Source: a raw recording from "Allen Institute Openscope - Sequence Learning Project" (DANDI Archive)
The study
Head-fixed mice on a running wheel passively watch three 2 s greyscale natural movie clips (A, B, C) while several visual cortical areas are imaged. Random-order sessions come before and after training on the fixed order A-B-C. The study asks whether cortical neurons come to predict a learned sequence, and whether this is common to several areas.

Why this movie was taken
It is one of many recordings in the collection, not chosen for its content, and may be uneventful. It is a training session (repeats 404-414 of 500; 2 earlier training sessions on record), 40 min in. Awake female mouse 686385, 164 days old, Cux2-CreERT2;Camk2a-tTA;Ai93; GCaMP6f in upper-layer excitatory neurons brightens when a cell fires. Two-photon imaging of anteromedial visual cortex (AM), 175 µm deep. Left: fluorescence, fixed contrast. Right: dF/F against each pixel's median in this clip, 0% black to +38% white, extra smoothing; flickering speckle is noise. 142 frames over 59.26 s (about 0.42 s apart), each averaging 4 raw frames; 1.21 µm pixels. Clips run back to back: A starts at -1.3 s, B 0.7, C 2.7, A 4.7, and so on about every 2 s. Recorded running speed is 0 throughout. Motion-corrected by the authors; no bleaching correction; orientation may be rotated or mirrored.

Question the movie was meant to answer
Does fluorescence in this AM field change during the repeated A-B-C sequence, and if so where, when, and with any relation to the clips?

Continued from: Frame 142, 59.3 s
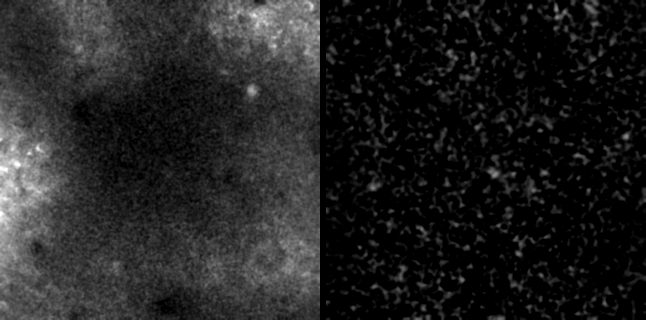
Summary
Upper-layer AM neurons integrate visual, thalamic and cortical input, and local inhibition normally keeps their firing sparse. Spikes admit calcium, and GCaMP6f reports it for a few frames. With the mouse stationary, this patch alternated near-silence (4.2, 16.4, 46.7 s) with brief events in widely spaced cells, usually cleared within one to three frames. Most sites fired once or at irregular moments, but four returned at fixed moments of the clips.

The most regular, at the edge of the dim zone, fired as clip B ended in all ten presentations (2.5, 8.4, 14.7, 20.6, 26.5, 32.8, 38.7, 44.6, 50.9, 56.7 s). Its burst size varied severalfold while its timing stayed within about 0.4 s. At 49.2 s another neuron showed a ring-shaped soma and probable dendrite brightening together.

The constant bright spot fired from 25.6 s for about three seconds, so it is probably a living cell. Diffuse rises came and went irregularly (1.3, 5.5, 13.9, 17.2, 49.2, 57.2 s), through neuropil activity or small focal shifts. By 59.3 s only faint patches remained.

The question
Yes. Fluorescence changes in scattered compact sites, and four are locked to the clips, more regularly than chance alignment of repeats would give. The late-B cell peaks 1.7-2.1 s into B, 10 of 10. A site on the opposite border of the dim zone rises as C starts, in at least 9 of 10 switches. A ragged, weak site rises around each A-to-B switch. A fourth cell fires 0.8-1.0 s into A in 6 of 9 complete presentations (11.8, 17.7, 29.8, 35.7, 41.6, 53.8 s). Diffuse rises follow no clip reliably.

Another recording of the same field, three days later with clips and grey in random order, helps separate content from prediction. There the late-B cell fired at the end of all seven B clips, whether grey, A, B or C came before and C, B or grey after. The A-to-B site fired as A ended whatever followed, and the mid-A cell fired in all five complete A clips. These three therefore follow clip content and need no learned order. The early-C site is unresolved: it rose clearly at one of three B-to-C switches and at none of five C onsets after grey or A. Sparse, precisely timed episodes of varying size are known in V1 during repeated natural movies (PMC8397750).

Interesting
The early-C site may depend on what precedes C. In an earlier session, six days before, it fired just after the four strong bursts of the late-B cell and not otherwise. It could inherit late-B drive with a delay, or signal the B-to-C change. Confidence is low, with few random-order B-to-C switches and running during some of them. All random-order trials, and B followed by grey, would test this.

The bright resting cell is raised from 25.6 to 28.6 s and quiet in most other frames. In the later session it shows plateaus lasting many seconds, across several clips. High resting signal could mean more indicator, raised calcium or an unhealthy cell. I am fairly confident it is active, but not why it is bright. A volume stack and nuclear-filling check would help.

At 49.6 s the probable dendrite is dark while its soma remains raised. This could reflect faster calcium clearance in thin processes. Confidence is low: it started dimmer and the soma had saturated. Faster, unclipped imaging with sparse labelling could compare decay rates.

